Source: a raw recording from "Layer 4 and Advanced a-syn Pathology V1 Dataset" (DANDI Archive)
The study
Alpha-synuclein preformed fibrils, which seed Lewy-like aggregates, were injected into mouse primary visual cortex (V1). Neuronal calcium was then imaged in vivo, in layer 4 at 3-6 months after injection and, in another mouse line, at an advanced stage of pathology.

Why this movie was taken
It is one of many runs in the collection, not chosen for what it shows. It is a spontaneous activity run from live Scnn1a-Cre:GCaMP8s mouse 1780, 3 months after injection, 300 µm deep in V1; the file does not say whether this mouse got fibrils or was a control. Two-photon imaging shows GCaMP8s, targeted mainly to layer 4 excitatory neurons; it brightens when they fire and does not label aggregates. Left: fluorescence. Right: the same field as dF/F against each pixel's 30th percentile in this clip, black 0% to white +60%; fine speckle is noise and embossed edges are tissue motion. The clip is 59.6 s from a 3000-frame run imaged at 10 Hz; four raw frames are averaged per frame (0.4 s), so faster events are blurred. Frames were rigidly aligned and smoothed; bleaching was not corrected. Scale is not recorded; the view may be rotated or mirrored.

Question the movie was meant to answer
What spontaneous calcium activity, if any, do the labelled V1 neurons show, where and when?

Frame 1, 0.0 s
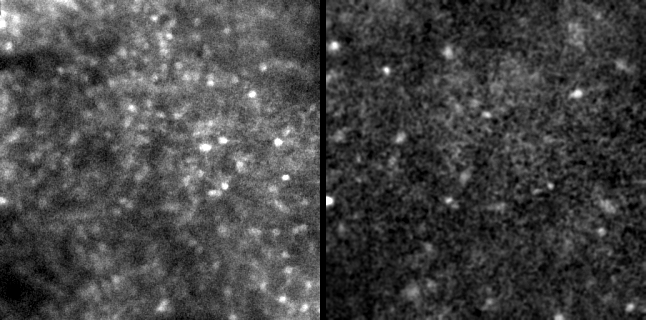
Excitatory neurons of mouse primary visual cortex, mostly in layer 4, are idling or firing without an imposed stimulus. These cells receive visual input from the thalamus, excite one another locally and pass signals mainly to layer 2/3, while inhibitory interneurons, not targeted here, restrain them. When a neuron spikes, calcium enters through voltage-gated channels and GCaMP8s brightens, then dims as calcium is cleared. Known work links fibril-seeded alpha-synuclein aggregation to synaptic and circuit dysfunction. This run samples ongoing activity, but it cannot reveal aggregates or tell us whether this mouse received fibrils.

At the start, activity is sparse and distributed: roughly a dozen compact, soma-like spots sit above their own baselines, scattered among many quiet neighbours, with no field-wide synchronous event. Several of the brightest cells in raw fluorescence, including a cluster right of centre, show little dF/F, so their brightness probably reflects strong indicator expression or steady calcium rather than a fresh burst. Another bright cell above them is elevated in both views and is a better candidate for recent firing. Faint, diffuse elevation in the upper half may be neuropil or out-of-focus activity. One frame cannot show whether these calcium signals are rising or decaying.

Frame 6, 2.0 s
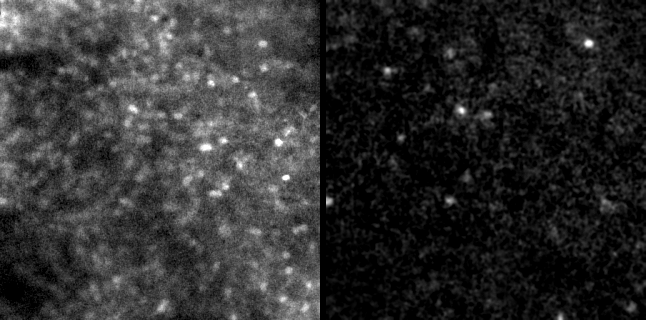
Layer 4 neurons are taking brief, overlapping turns rather than firing as one population. The bright cell above the right-of-centre cluster loses most of its calcium signal within 0.8 s and the rest by 1.2 s, confirming that the first frame caught it decaying. The strongest firers are two left-side cells, one toward the upper left and one on the left edge, which stay bright to 1.6 s and weaken only by 2.0 s. A neuron near the upper right rises from about 0.8 s and stays bright to 2.0 s. All three probably keep spiking, since GCaMP8s is known to decay within hundreds of milliseconds after brief firing.

Near the field's centre, one cell flares at about 1.2 s and fades as its close neighbour brightens at 2.0 s. A cell farther below also peaks near 1.2 s, so a few neurons may share input, but one coincidence cannot establish coupling.

Diffuse signal spreads across most of the field by 1.2 s, then drops sharply. Falling neuropil activity, from axons and dendrites, could explain this; so could slight axial motion. Active somata remaining bright argues against simple global dimming alone.

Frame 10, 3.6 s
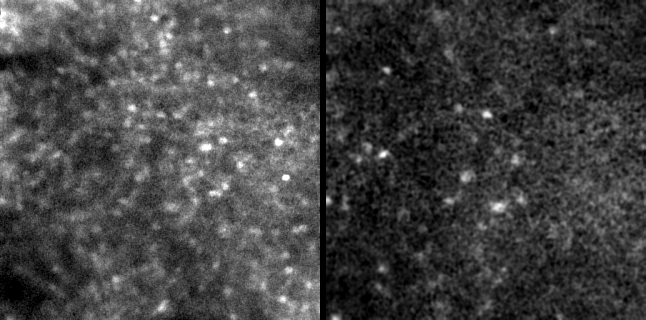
Activity passes from one small set of layer 4 neurons to another while the surrounding tissue goes from quiet to active. The upper-right neuron and the central cell that were bright at 2.0 s fade over about 1 s, consistent with spiking slowing or stopping while calcium is cleared. Meanwhile the central cell's neighbour strengthens through 3.6 s, a neuron below and right of centre rises from 2.8 s, and others join by 3.2 s, including a small group toward the left edge. Their staggered onsets suggest distributed recruitment rather than one shared burst.

Diffuse signal nearly vanishes at 2.4 s, then returns first on the left and lower side, reaching the right by 3.6 s. This could be a travelling wave of neuropil activity, known in spontaneous cortex, but tissue tilting through the focal plane could produce a similar sweep. The background lift also inflates somatic dF/F slightly, though the new somata stand clearly above it.

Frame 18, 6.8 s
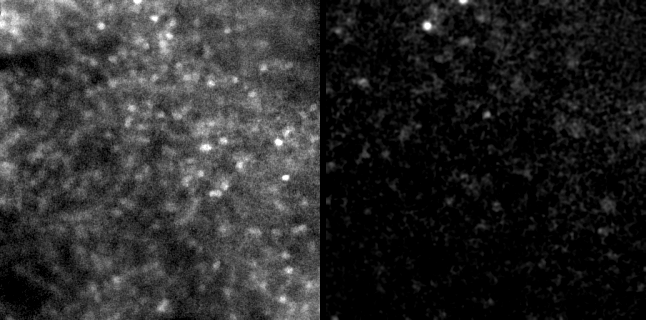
Layer 4 activity stays sparse but changes hands again, and the earlier set shuts down at different rates. The neuron below and right of centre peaks at 4.0 s, loses half its signal in a little over a second and has almost gone by 6.4 s, while the brightest cell of the left group holds its peak to 4.4 s and tapers until about 6.8 s, probably because its spiking winds down more slowly. A neuron just above the field's centre weakens by 4.8 s, brightens again at 5.6 s and then declines: a second calcium transient, probably a fresh round of spikes.

By 5.6 s two neurons near the upper edge are strongly on, the lower one after a weaker rise from 4.4 s, and both stay bright to 6.8 s, suggesting sustained firing. Their strong phase coincides with a field-wide diffuse lift, perhaps a shared rise in neuropil input, yet they remain active as it collapses. That lift shows no clear sweep at onset, so it does not strengthen the travelling-wave idea; its loss, earliest in the lower field, could still reflect axial tilt.

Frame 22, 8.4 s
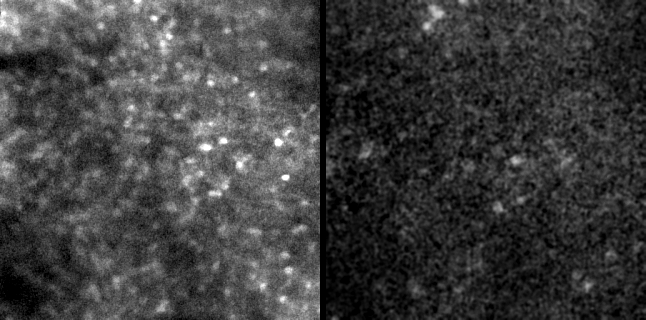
Layer 4 passes through a lull, then recruits a different set of neurons. Diffuse signal almost disappears at 7.2 s, yet one of the upper-edge pair still holds its calcium and fades only gradually; by 8.4 s a cell beside it is brightening, another local handover. Beside the bright right-of-centre cluster, one neuron rises at 7.6 s, before the background recovers, and forms a ring at 8.0 s. GCaMP is normally kept out of the nucleus, so the ring supports a real somatic transient, probably a short burst; its dF/F has largely fallen by 8.4 s.

Two lower-field neurons flare at 8.0 s and are already weakening as new spots appear near the centre and left edge. Diffuse signal returns mainly in the centre and right, then fills the field, unlike the earlier left-first rise, so no fixed wave direction emerges. At 7.2 s the tissue between cells is about 14% dimmer than usual, while steadily bright somata keep their full contrast above it. Lost focus would blur the somata first, so slow fluctuations in neuropil activity, recurring every 2-3 s, fit these lulls better than axial motion.

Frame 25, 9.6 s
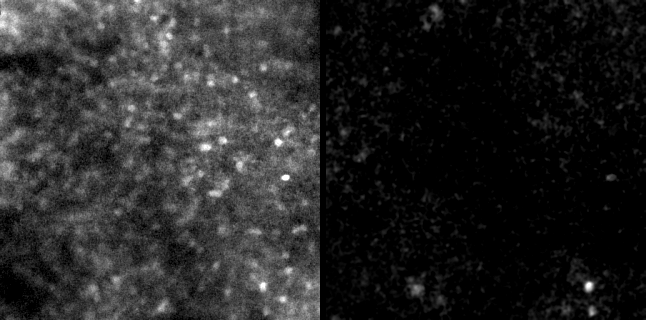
Layer 4 returns to a lull, with a local burst of activity in the lower right as the rest quiets. The central somata seen at 8.4 s lose most of their calcium signal by 8.8 s, so those were brief transients or focus shifts. The upper-edge pair and a left-edge cell fade more slowly.

In the lower right, a neuron faintly active at 8.4 s sits in a diffuse glow at 8.8 s, then brightens sharply at 9.2 s with a neighbour just below it. Both stay lit at 9.6 s after the glow has gone, and the brighter one also gains raw fluorescence, which favours real spiking. The glow could be local neuropil input shared by the pair, or out-of-focus fluorescence. A neuron lower left peaks at about 9.2 s too, hinting at common drive.

Diffuse signal now collapses centrally first and lingers in the lower field, the reverse of the 6.8 s fall. A fixed tilt therefore explains these fluctuations poorly, though variable motion still could.

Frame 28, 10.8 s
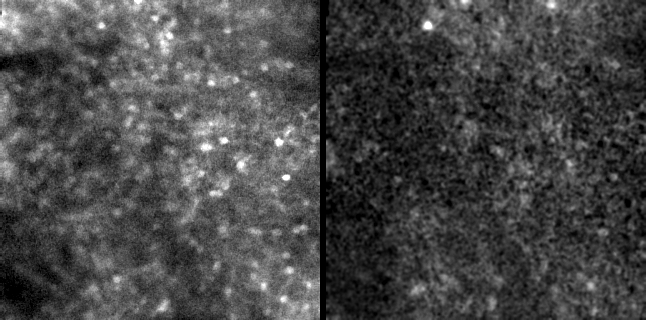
Layer 4 reaches one of its quietest moments, then diffuse activity rebounds and a neuron in the upper-edge group fires strongly. At 10.0 s diffuse signal is nearly gone, and the lower-right pair is losing its calcium. Its brighter member declines steadily in dF/F and raw fluorescence through 10.8 s, as expected if its burst ended and calcium is being cleared.

In the upper-edge group, the lower soma emerges as a small spot at 10.4 s and becomes the brightest active cell by 10.8 s. Its compact shape, matching raw increase and excess over the background favour a fresh burst of spikes. Two more spots light at the top border, perhaps sharing its drive.

Diffuse signal returns weakly, mainly in the lower field, at 10.4 s, then rises broadly by 10.8 s, least on the left. This is about 2.4 s after the previous rise, consistent with slow fluctuations in network drive, although repeated axial motion remains possible. Fainter central spots may mostly reflect this lift.

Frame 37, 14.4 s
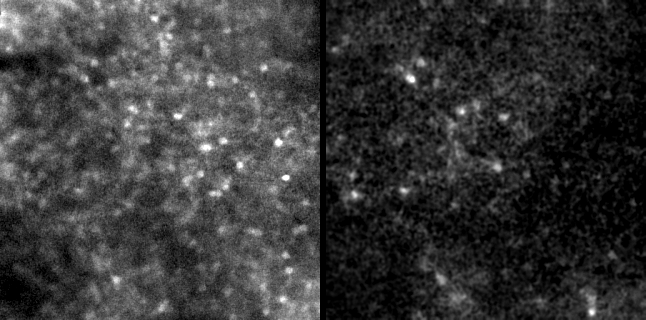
Layer 4 activity shifts from the upper edge and right side toward the centre and left, still through small, staggered sets of neurons. The upper-edge neuron holds its calcium at 11.2 s, then fades over about 2 s. One soma right of centre flares at 11.2 s and is quiet by 12.0 s; another, always bright in raw fluorescence, brightens briefly around 13.2 s. Strong resting brightness therefore does not mean a cell is silent.

In the lower right, a neuron still lit after the earlier burst strengthens again at 11.2 s, then fades as the one below it takes over from 12.0 s and stays active to 14.4 s. The surrounding glow may be shared neuropil input.

Diffuse signal drops after 11.2 s and almost vanishes on the right, yet a central neuron stays bright from 12.8 s. By 14.4 s several somata, including an upper-left pair, brighten together in both views, favouring real spiking over background. Faint streaks beside a central soma could be dendrites or residual motion.

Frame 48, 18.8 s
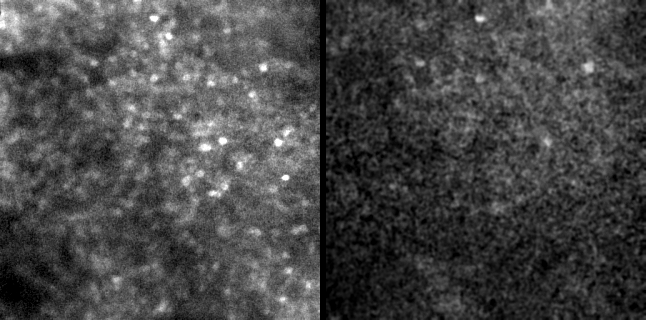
Layer 4 activity passes from the upper-left and central neurons to cells at the upper edge and right, with a deep lull between. The upper-left pair peaks together around 15.2 s, when the upper cell catches up with its neighbour. Both stay lit at 16.0 s while diffuse signal almost disappears, so their calcium does not simply follow the background. The lower cell fades gradually and is still faintly active at 18.0 s. That is long for GCaMP8s after one brief burst, so its spiking probably continued and tapered. A left-edge cell also lasts until 18.0 s, whereas the central neuron loses most of its signal by 16.0 s.

An upper-edge neuron is active from about 16.4 s and brighter at 18.8 s. A right-of-centre soma joins by 18.0 s, before the background rises, and an upper-right neuron follows by 18.8 s, also brighter in raw fluorescence, favouring fresh spiking.

Diffuse signal returns weakly at 16.8 s, then broadly by 18.8 s, strongest in the upper and right field. In the lull at 15.6-16.0 s the tissue between cells dims by 12-16% while steadily bright somata keep their contrast, so waning neuropil activity explains it better than lost focus.

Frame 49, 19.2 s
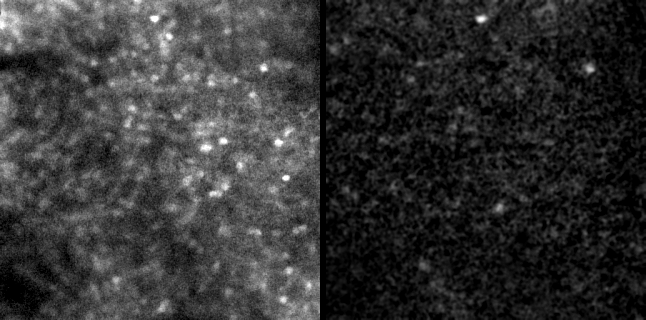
Layer 4 starts to quieten within 0.4 s, leaving only a few neurons active. The diffuse signal falls by more than half across the field, yet the upper-edge neuron stays bright and even strengthens, so its spiking probably continues. The upper-right neuron also holds most of its calcium, dimming slightly, as expected if its firing is tapering. Both outlasting the background supports real somatic activity at 18.8 s rather than a lift from neuropil.

The right-of-centre soma, one of the cells that is always bright in raw fluorescence, loses nearly all its transient, and a weaker upper-left cell fades too. Losses this fast fit short bursts, but they coincide with the background fall, so a focus shift may contribute. Below the field's centre, a cell faintly raised at 18.8 s becomes a compact spot as its surroundings darken and gains raw fluorescence too, which favours fresh firing.

So quick a field-wide drop could be neuropil drive waning or axial motion.

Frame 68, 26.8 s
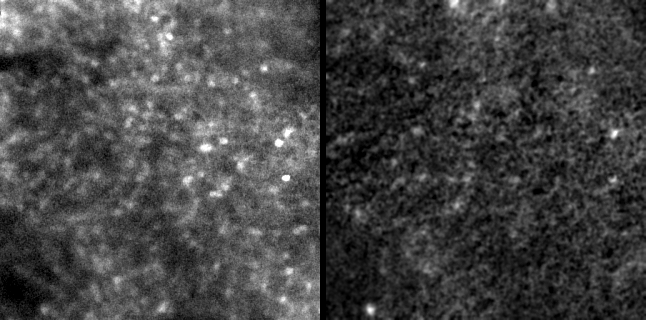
Layer 4 goes through its longest lull so far, then recruits neurons in several bouts. By 20.4 s almost the whole field is at or below baseline, and only the upper-edge neuron stays clearly lit. Its calcium fades to a faint spot by 21.6 s, probably as its sustained firing tapers.

Diffuse signal recovers from 22.8 s. The same upper-edge neuron then fires again, peaking at 23.6 s in both views and outlasting the background at 24.0 s, while the upper-left pair and a few cells between them brighten more weakly. This local cluster of reactivation may reflect shared input. At 24.4 s another upper-left neuron and one at the lower-left border flare, and the upper-right neuron modestly reactivates. All but vanish at 25.6 s along with the background. The lower-left neuron is bright again from 26.0 s, suggesting a second burst, and a right-edge neuron joins it by 26.4 s, gaining raw fluorescence too.

The long gap argues against a regular 2-3 s rhythm. Embossed texture at 26.8 s shows tissue motion, so the top-border patches and the weaker spot on a constantly bright right-side cell may not be firing.

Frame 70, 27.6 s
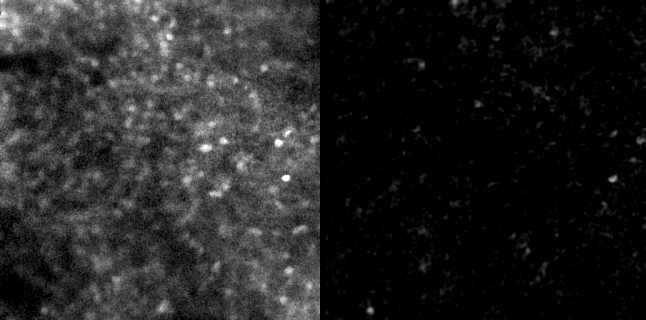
Layer 4 falls back into a deep lull within 0.8 s, ending the second bout. The lower-left neuron and the right-edge neuron dim stepwise through 27.2 and 27.6 s, as expected if their bursts have stopped and calcium is being cleared. The right-edge cell loses raw fluorescence too, but the lower-left cell stays visible above a nearly black background, so its signal does not simply follow the surroundings.

A neuron just above the field's centre, weak at 26.8 s, flares at 27.2 s while the background is already falling, then fades by 27.6 s. That opposite timing favours a brief burst of spikes, though a single frame at its peak leaves some doubt.

The constantly bright right-side cell now shows a one-sided crescent of dF/F, more like lateral displacement of a bright soma than firing. With motion evident here, the rapid field-wide loss could be neuropil input ending, tissue leaving focus, or both.

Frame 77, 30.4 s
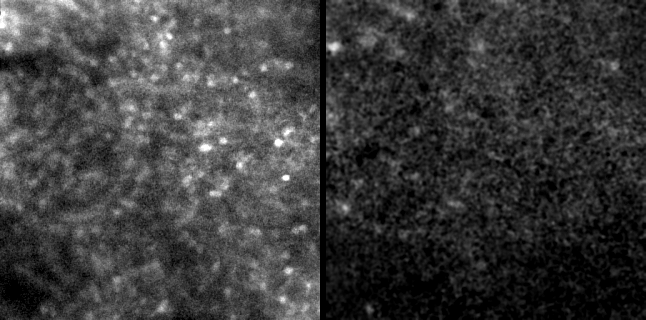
Layer 4 sinks to its deepest lull yet, then a few neurons at the field's margins become active. The lower-left neuron alone stays clearly lit at 28.0 s; by 28.4 s it too almost vanishes. The tissue between cells is then about a fifth dimmer than usual, yet steadily bright somata keep over 90% of their contrast above it, so this lull is mainly a loss of diffuse signal, probably neuropil activity, rather than of focus. At 28.8 s diffuse signal rebounds, the lower-left neuron brightens and an upper-right neuron flares in both views. The lower-left cell gains far more than its surroundings and then decays over about 1.5 s, so it probably fires a new burst.

A neuron near the upper-left edge follows. It is faint at 28.8 s, strong by 29.6 s, and stays bright at 30.0 s as the background collapses, with a matching raw spot at 30.4 s. Continued spiking probably sustains it. A left-edge neuron joins at 30.4 s as diffuse signal returns, except in the lower field.

Swings this fast are within reach of GCaMP8s if neuropil input switches; small axial motion may add to them.

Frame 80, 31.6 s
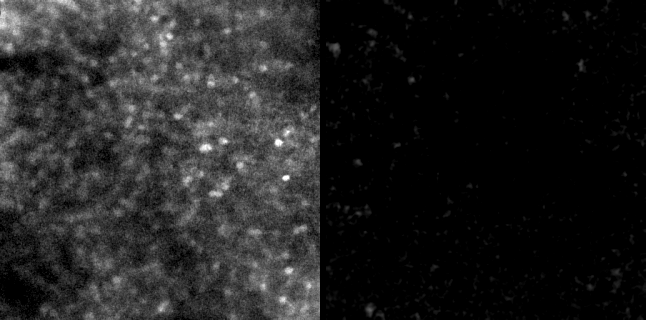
Layer 4 falls into another near-complete lull by 31.6 s, with a few marginal neurons still holding calcium. The upper-left-edge neuron stays bright through 31.2 s, then dims but remains visible against the dark surroundings, so its prolonged firing is probably tapering. The left-edge neuron that joined at 30.4 s is much weaker by 30.8 s, consistent with a shorter burst. Two others take brief turns: a soma inward from the upper-left neuron lights at 30.8 s, and one in the upper right at 31.2 s. Both leave faint spots at 31.6 s, as does the lower-left neuron, so their signals outlast the background.

Diffuse signal retreats from the lower field at 30.8 s, returns there, especially toward the right, at 31.2 s, then vanishes almost everywhere within 0.4 s. Through that last drop the tissue between cells dims by about 13% while steadily bright somata keep almost all their contrast, which favours a loss of neuropil activity over lost focus. Because neuropil light also falls on somatic pixels, weak transients can sink below baseline with it, so the lull need not mean that every dimmed neuron stopped firing.

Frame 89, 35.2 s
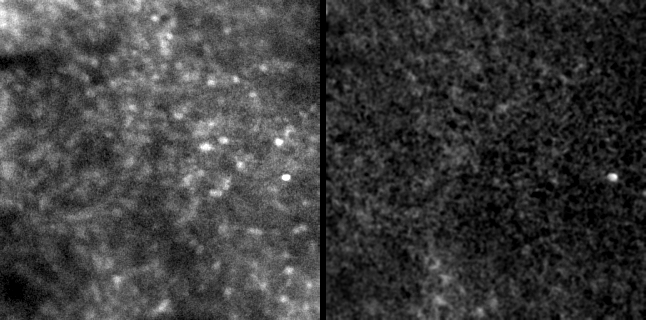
Layer 4 reaches its most complete lull, then sends a few neurons through short, staggered bursts before one right-side cell fires strongly. At 32.0 s almost no soma exceeds baseline. The steadily bright somata stay sharp in raw fluorescence and keep about 90% of their contrast, while the tissue between them is about a fifth dimmer. This looks mainly like a loss of neuropil signal, which also drags weakly active somata below baseline, with at most a small focus shift.

By 32.8 s diffuse signal returns, mainly on the left, with several left-side somata. A neuron left of and below centre, faint then, peaks around 33.2-33.6 s and declines through 34.4 s. It outlasts the collapsing background, as expected for calcium clearing after real spiking. A right-of-centre soma peaks at 33.6 s, also brighter in raw fluorescence, but fades sooner.

At 35.2 s a constantly bright right-side cell fills with dF/F and gains raw fluorescence. Unlike the earlier crescent, this compact signal favours a strong burst, while its equally bright neighbours barely change. The lower-central patches are blurrier, and could be neuropil or focus change.

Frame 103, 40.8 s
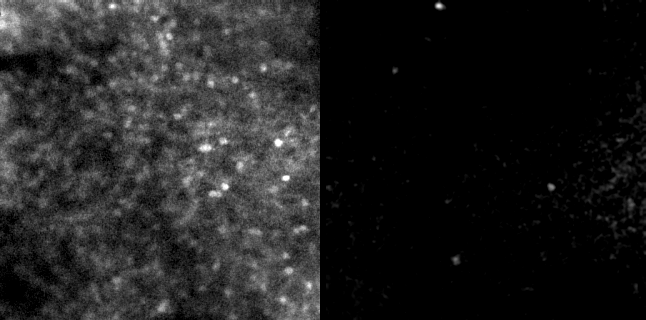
Layer 4 stays sparse, but two separated neurons fire together before activity passes to the right side and the top border. The right-side cell's calcium falls from 36.0 s and is faint at 37.2 s. At 36.8 s a soma near the centre and another above the right-of-centre cluster flare within one 0.4 s frame, gaining about a third and a fifth in raw fluorescence, and lose most of it by 37.2 s: a brief, near-synchronous burst, perhaps from shared input. The fainter, blurrier central spots are less certain, because bright somata lose about a tenth of their contrast from 35.6 to 38.0 s while diffuse signal barely changes, as in a slight focus shift.

The right-side cell rises again at 38.0-38.4 s, suggesting a second burst, while a lower-right neuron active from 37.6 s keeps its signal to about 40.4 s. A soma in the right-of-centre cluster brightens in both views at 38.8 s and stays lit to 40.8 s. A right-edge neuron and the top-border neuron both peak around 39.6 s; the top-border cell remains strong after the background collapses, so it probably keeps spiking.

Diffuse signal swells mainly on the right at 40.0 s, where the right-side cell appears as a dark hole. Light added by neuropil or out-of-focus tissue would raise an already bright soma proportionally less, so the hole need not mean inhibition; motion may contribute.

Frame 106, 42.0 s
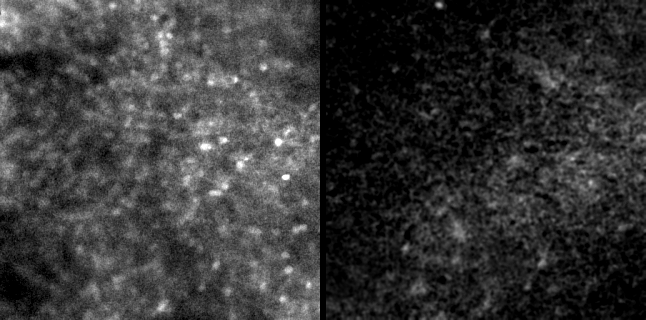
The bursts carried over from the last bout now end one by one, and layer 4 moves into a diffuse upswing with little clear new somatic firing. The soma in the right-of-centre cluster is weaker by 41.2 s and lost from dF/F by 42.0 s, and its raw fluorescence drops too, as expected once spiking stops and calcium is cleared. A neuron below the field's centre instead strengthens to about 41.2-41.6 s, then fades by 42.0 s. The top-border neuron is strong through 41.2 s and dims from 41.6 s, but is still visible at 42.0 s, so its firing was probably more sustained.

Diffuse signal is patchy at 41.2 s, builds in the lower and right field by 41.6 s, then rises sharply at 42.0 s in the centre and right while the upper left stays dark. Neuropil input or axial motion could produce this. Bright cluster somata again appear as holes, supporting the proportional explanation over inhibition. Blurry patches, including one below centre, are weak evidence of firing.

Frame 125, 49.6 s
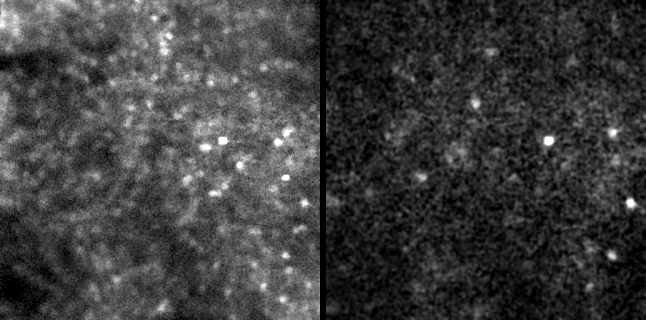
A right-of-centre layer 4 neuron fires the most intense burst so far, while a lower-right neuron fires repeatedly. The lower-right cell switches on at 43.2 s, is strongest around 43.6-44.8 s in both views, weakens to 46.4 s, jumps again at 46.8 s, sinks to a faint spot at 48.4 s and is bright again at 49.6 s, so it probably fires in separate bouts of spikes.

The right-of-centre soma rises from 46.4 s, and at 47.2 s it flares strongly with thin, beaded processes extending from it above, below and to one side. These are probably its dendrites, where back-propagating spikes admit calcium. They are clear in that one 0.4 s frame and gone by 47.6 s, while the soma stays bright through 49.6 s, as expected because thin processes clear calcium faster, though a focus shift could contribute.

An upper-edge neuron is active from about 45 to 49.6 s, and a cell just above centre from about 47.6 s, peaking near 49.2 s. At 49.6 s a right-edge neuron and an upper-right neighbour switch on within one frame, both brighter in raw fluorescence, perhaps through shared input. Diffuse signal is moderately raised at that moment, so neuropil drive may be high too, but both stand far above it.

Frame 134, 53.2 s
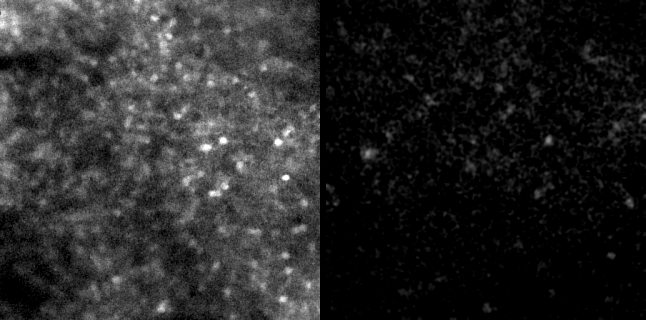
Layer 4's strongest burst continues through repeated firing, then subsides as another lull sets in. The right-of-centre soma weakens at 50.4 s but recovers by 51.2 s and stays strong at 52.0 s while its surroundings remain dim, so it probably fired more spikes rather than slowly clearing one calcium load. The lower-right neuron also nearly fades by 50.8-51.2 s, then brightens again at 52.0 s, supporting separate bouts. The right-edge neuron declines more gradually, and its upper-right neighbour is weak by 51.2 s. Elsewhere, different upper-left somata light briefly at 50.4 and 52.0 s, consistent with short bursts.

Diffuse signal leaves the lower field by 52.8 s, then collapses almost everywhere by 53.2 s. The earlier active somata survive only faintly, partly because calcium is being cleared, though falling neuropil input or axial motion may add to the loss. A left-side patch brightens against this fall, perhaps a neuron starting to fire, but its blurred outline leaves a focus shift possible.

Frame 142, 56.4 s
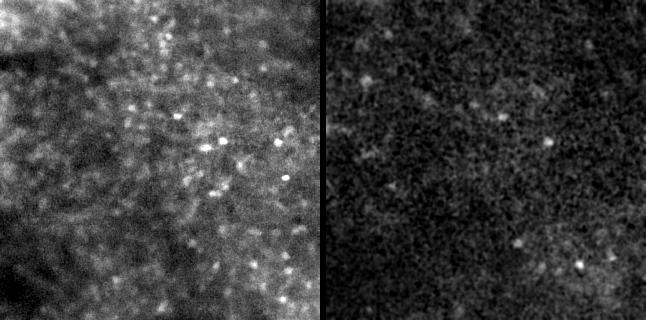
Layer 4 passes from a quiet spell with a few lone firers to near-simultaneous recruitment of several right-side neurons. An upper-left neuron is bright by 54.4 s against an almost black background, with a matching raw spot. It holds through 55.2 s and fades by 56.4 s, so it probably fired a short train rather than one spike. A constantly bright right-side cell stays modestly active until 54.8 s, then dims.

Between 55.2 and 56.0 s, a lower-right neuron switches on strongly in both views, along with a neighbour, a soma near the centre and the right-of-centre soma, which had almost faded and so probably fires again. Their compact onset in dim surroundings favours spiking, perhaps from shared input. By 56.4 s the lower-right neighbour weakens, the central soma holds and another upper-left soma joins.

Diffuse glow gathers around the lower-right cells only after they light up. Here it cannot be what made them appear active, and might include their local processes, though motion remains possible.

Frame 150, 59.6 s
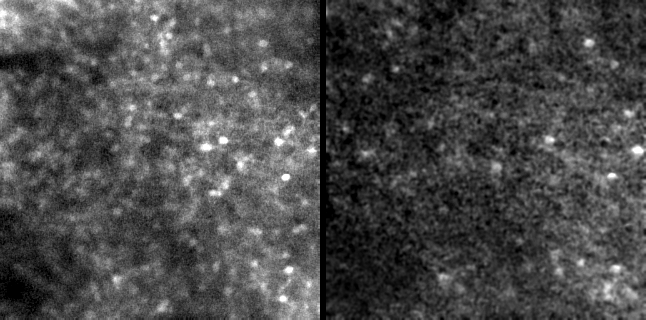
Layer 4 ends the clip with another handover, from the lower-right neurons to a widely separated pair and then to the right edge. By 56.8 s the lower-right neuron and the central soma have lost much of their calcium signal as the background darkens, so their bursts probably ended, though focus may contribute. The right-of-centre soma dips until 57.2 s, then is strong by 57.6 s and stands far above the modest rise around it, which favours renewed spiking. A left-side neuron, already emerging at 56.8 s, peaks with it around 58.0-58.4 s and is fading by 59.2 s. Shared input could link them across the field, but so could coincidence.

By 59.2 s a right-edge neuron fires strongly in both views, an upper-right neuron strengthens through 59.6 s, and the right-of-centre soma is still active. Diffuse signal rises mainly on the right, and the lower-right group reappears weakly within it, so neuropil may contribute there. The constantly bright right-side cell shows a flattened cap of dF/F, which could be displacement rather than firing.

